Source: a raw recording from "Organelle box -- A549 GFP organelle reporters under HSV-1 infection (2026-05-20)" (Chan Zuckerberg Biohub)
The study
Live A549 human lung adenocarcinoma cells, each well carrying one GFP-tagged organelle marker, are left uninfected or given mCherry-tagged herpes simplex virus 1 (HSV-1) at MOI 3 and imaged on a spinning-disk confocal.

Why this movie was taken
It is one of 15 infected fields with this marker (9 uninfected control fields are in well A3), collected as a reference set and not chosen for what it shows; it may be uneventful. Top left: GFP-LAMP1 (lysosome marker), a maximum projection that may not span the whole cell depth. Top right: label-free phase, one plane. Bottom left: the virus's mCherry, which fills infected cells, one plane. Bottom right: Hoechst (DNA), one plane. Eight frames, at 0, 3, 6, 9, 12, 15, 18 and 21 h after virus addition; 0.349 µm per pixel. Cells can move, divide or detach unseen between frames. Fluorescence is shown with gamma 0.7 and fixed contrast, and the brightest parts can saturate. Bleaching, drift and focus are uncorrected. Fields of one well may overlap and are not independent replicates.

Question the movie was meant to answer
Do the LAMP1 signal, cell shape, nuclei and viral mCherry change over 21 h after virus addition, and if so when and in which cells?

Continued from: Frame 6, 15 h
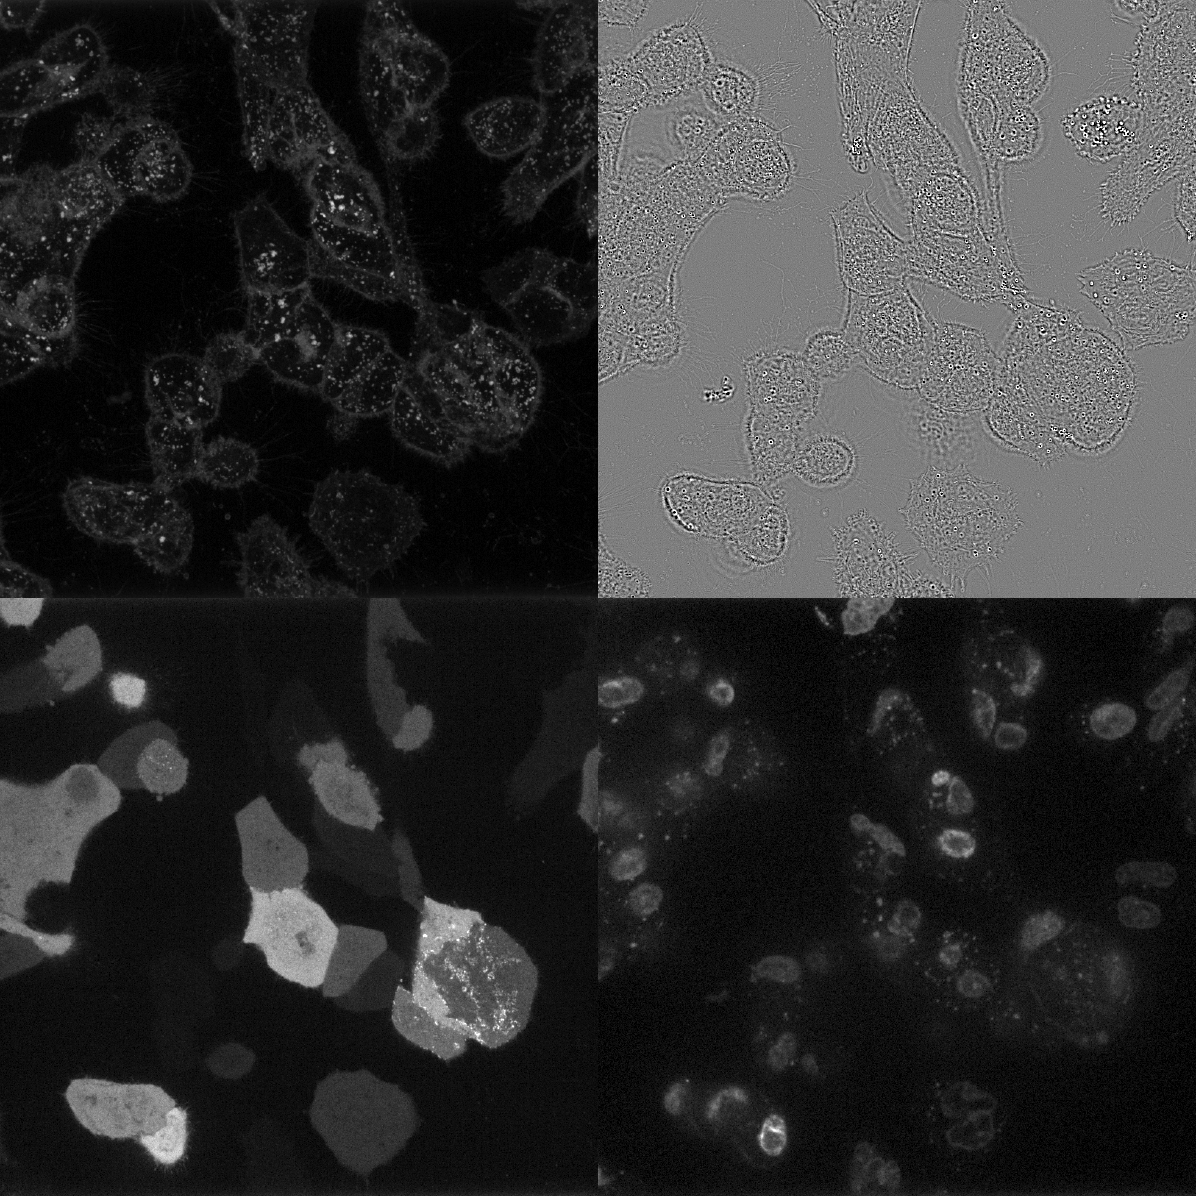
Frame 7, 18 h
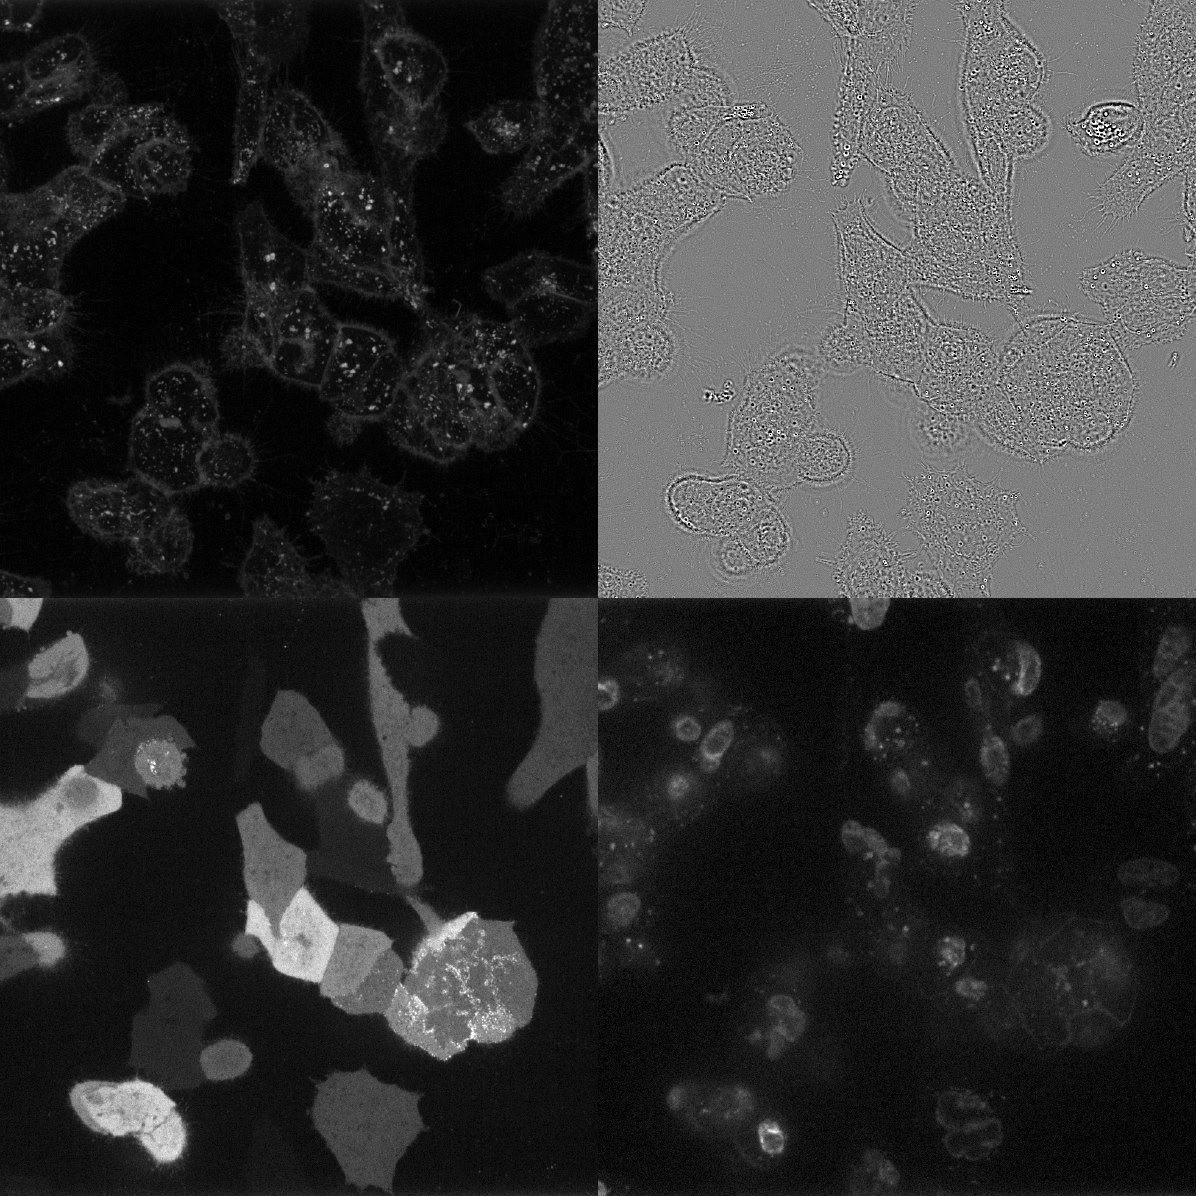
Cell merging is probably now a main route of change. In the large rounded body, much of the bright strip alongside has given way to an intermediate mCherry level while the body itself has brightened, as mixing of their cytoplasm would produce. Thin Hoechst lines there partly coincide with the outer edge and with the LAMP1-lined border of a small lobe, so they look more like cell boundaries than nuclear rims, and that lobe is probably not fully joined. Branching tracks of mCherry puncta cross the interior. In the lower cord, now clearly positive, two cells that had a LAMP1 border between them share one outline, and their nuclei lie together, another likely fusion.

Equal brightness alone remains weak evidence. An elongated cell has doubled its signal to match its rounded neighbour, by fusion or by catching up. The lower group's two matched cells differ again, with the formerly dim one now brighter, so they probably had not mixed. One bright cell keeps a sharp boundary against the dimmer neighbour that indents it.

A long flat cell is also clearly positive. The small collapsed sphere is gone, leaving a faint blur; it may have detached or lysed.

The rounded, still mCherry-negative cell has shrunk, its nucleus is smaller and its LAMP1 compacted, suggesting injury without detectable expression, while two flat negative cells nearby look unchanged. Coarse LAMP1 bodies now appear in more mCherry-positive cells, probably lysosomal enlargement or clustering, though rounding may contribute.

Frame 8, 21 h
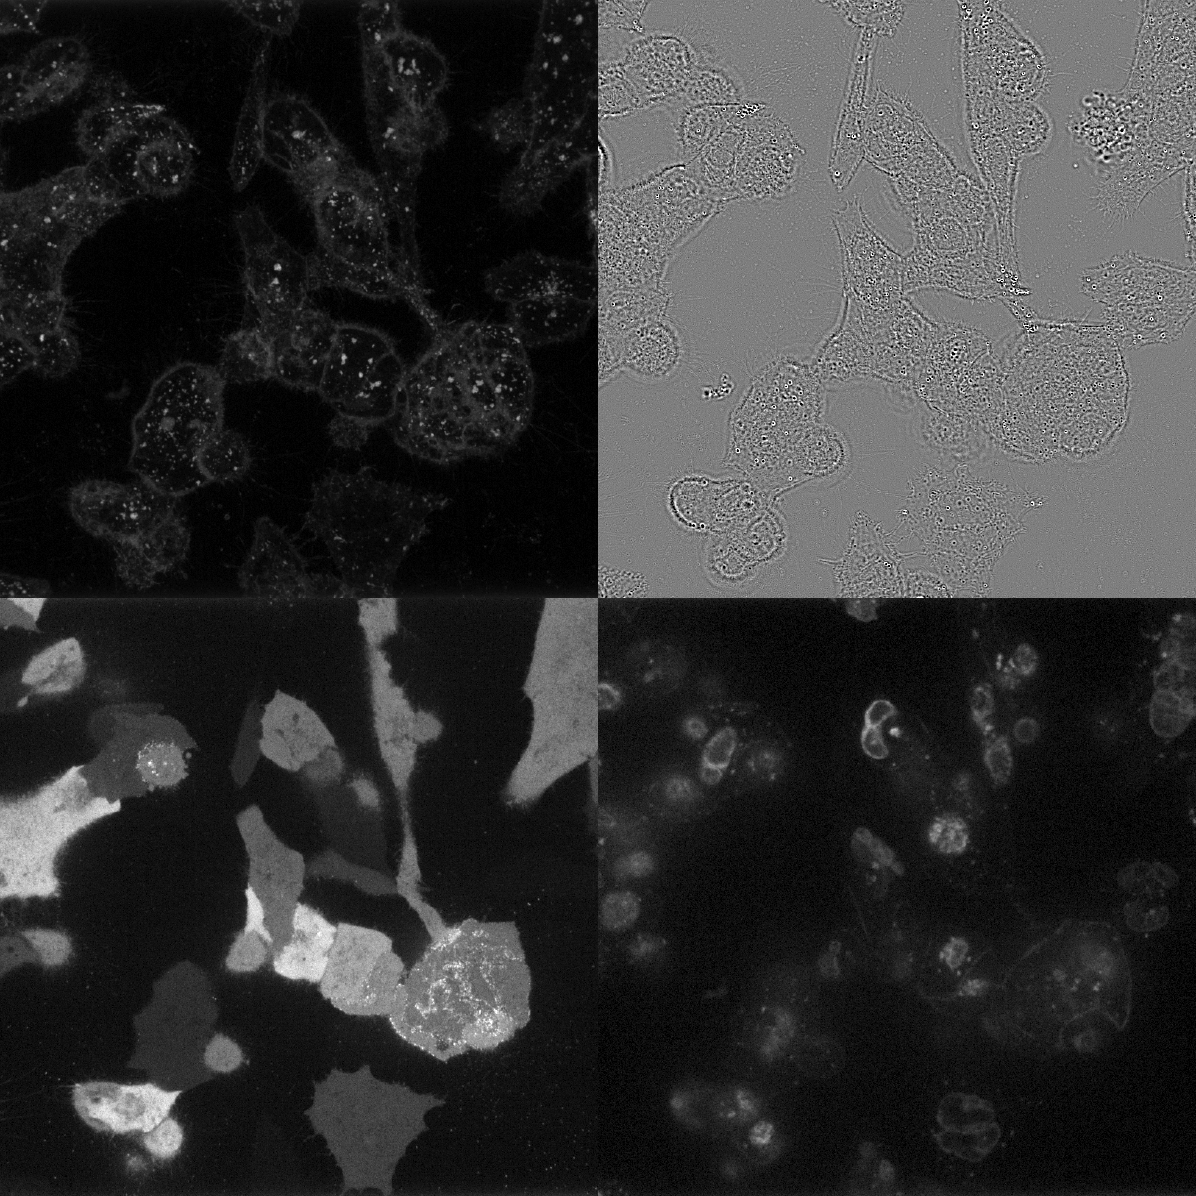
Infection has moved further into syncytium formation and cell death. The large rounded body has absorbed nearly all of the bright strip, and both have settled to a similar, lower mCherry level with the branching puncta rearranged, consistent with cytoplasmic mixing after fusion. Its small brighter lobe still has a distinct border, so joining there is incomplete. The merged lower cord remains one body. In the adjoining pair both cells have brightened and a step persists, so merging is not shown, and the bright cell with the indenting neighbour keeps its boundary.

The shrunken mCherry-negative cell has broken into a cluster of blebs and nearly lost its nuclear Hoechst signal, resembling apoptosis; infection below detection or bystander stress could explain it. The two flat cells nearby now have irregular nuclei, and at least one shows mCherry barely above background, so they may be late infections.

Fine mCherry specks have increased about fourfold on the bare substrate since 18 h. They are absent from uninfected fields, so they are probably shed virus particles or fragments of infected cells.

A narrow cell that was just detectable at 18 h is now clearly positive. Its brighter neighbour shows a lobed, strongly rimmed nucleus, indicating continued chromatin marginalisation. Coarse LAMP1 bodies persist, notably in the fused body. Fewer puncta are detectable overall, but uninfected fields fade too, so this is not evidence of lysosome loss caused by infection.

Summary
HSV-1 infection accompanied the change of a cohesive A549 sheet into contracted, partly fused islands, with infected cells progressing at different speeds. At 0–3 h, cells were spread and mCherry-negative, with dispersed LAMP1 puncta. Four cells expressed distinct mCherry at 6 h, about twenty at 9 h and more than twenty at 12 h; further cells became positive through 21 h. Staggered onset probably reflects unequal genome doses or start times, though later onset could include secondary spread.

Retraction began by 6 h, before most cells were detectably positive. Bare area grew from none to about 2% at 6 h, 17% at 9 h, 33% at 12 h and 44% at 21 h, whereas uninfected fields closed their gaps. Some infected nuclei developed a bright DNA rim around a dark interior from 9 h, consistent with viral replication compartments displacing chromatin. From 15 h, a punctate-mCherry cell and its neighbour became one large rounded body, which by 21 h had nearly absorbed an adjacent bright strip, and two lower cells merged by 18 h, so fusion is likely. Lysosomes became coarser in several infected cells. One cell without detectable mCherry shrank and then blebbed, and mCherry specks accumulated outside cells at 21 h.

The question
This movie answers it in large part. The mCherry timing is clear: absent at 0 and 3 h, present at 6 h, and in most remaining cells by 21 h. Cell retraction is clear from 6 h, fastest to 12 h, includes mCherry-negative cells, and is absent from three uninfected fields. Those fields were sparser and came from one other well, so infection is the likely but not proven cause. Nuclear rimming is convincing in individual infected cells from 9 h. Nuclear profiles also shrink here and not in uninfected fields, though focus contributes; Hoechst fades in both, so general dimming is not a specific sign. Large LAMP1 bodies become more prominent in infected fields and not in uninfected ones, but rounding and projection could contribute. Loss of small LAMP1 puncta occurs in both and cannot be credited to infection. Per-cell measurements and an equally dense uninfected well are still needed.

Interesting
1. Retraction and mCherry expression are uncoupled. Many cells contracted before detectable mCherry, whereas a flat cell below the islands, positive at 15 h, was still spread at 21 h. Uninfected fields spread instead, so imaging alone is an unlikely cause; early viral effects, signals from neighbours or a difference between the wells remain. The mismatch is fairly certain, its cause is not. Immediate-early protein staining, UV-inactivated virus and density-matched uninfected wells would help separate these.

2. The fused body carries branching mCherry puncta, first seen in one cell at 9 h before strong diffuse signal. They could be endocytosed neighbour material, aggregates or mCherry on internal membranes. Fusion is likely, puncta identity unknown. Equal brightness can mislead: two lower cells matched at 15 h and differed again at 18 h. Differently labelled co-cultures, glycoprotein B or H blockade, and LAMP1 colocalisation in matched planes would test this.

3. A mCherry-negative cell rounded, shrank by 18 h and blebbed by 21 h. It may be a bystander or an abortively infected cell. Death is likely, apoptosis less certain. Caspase reporters combined with viral genome detection would distinguish these.

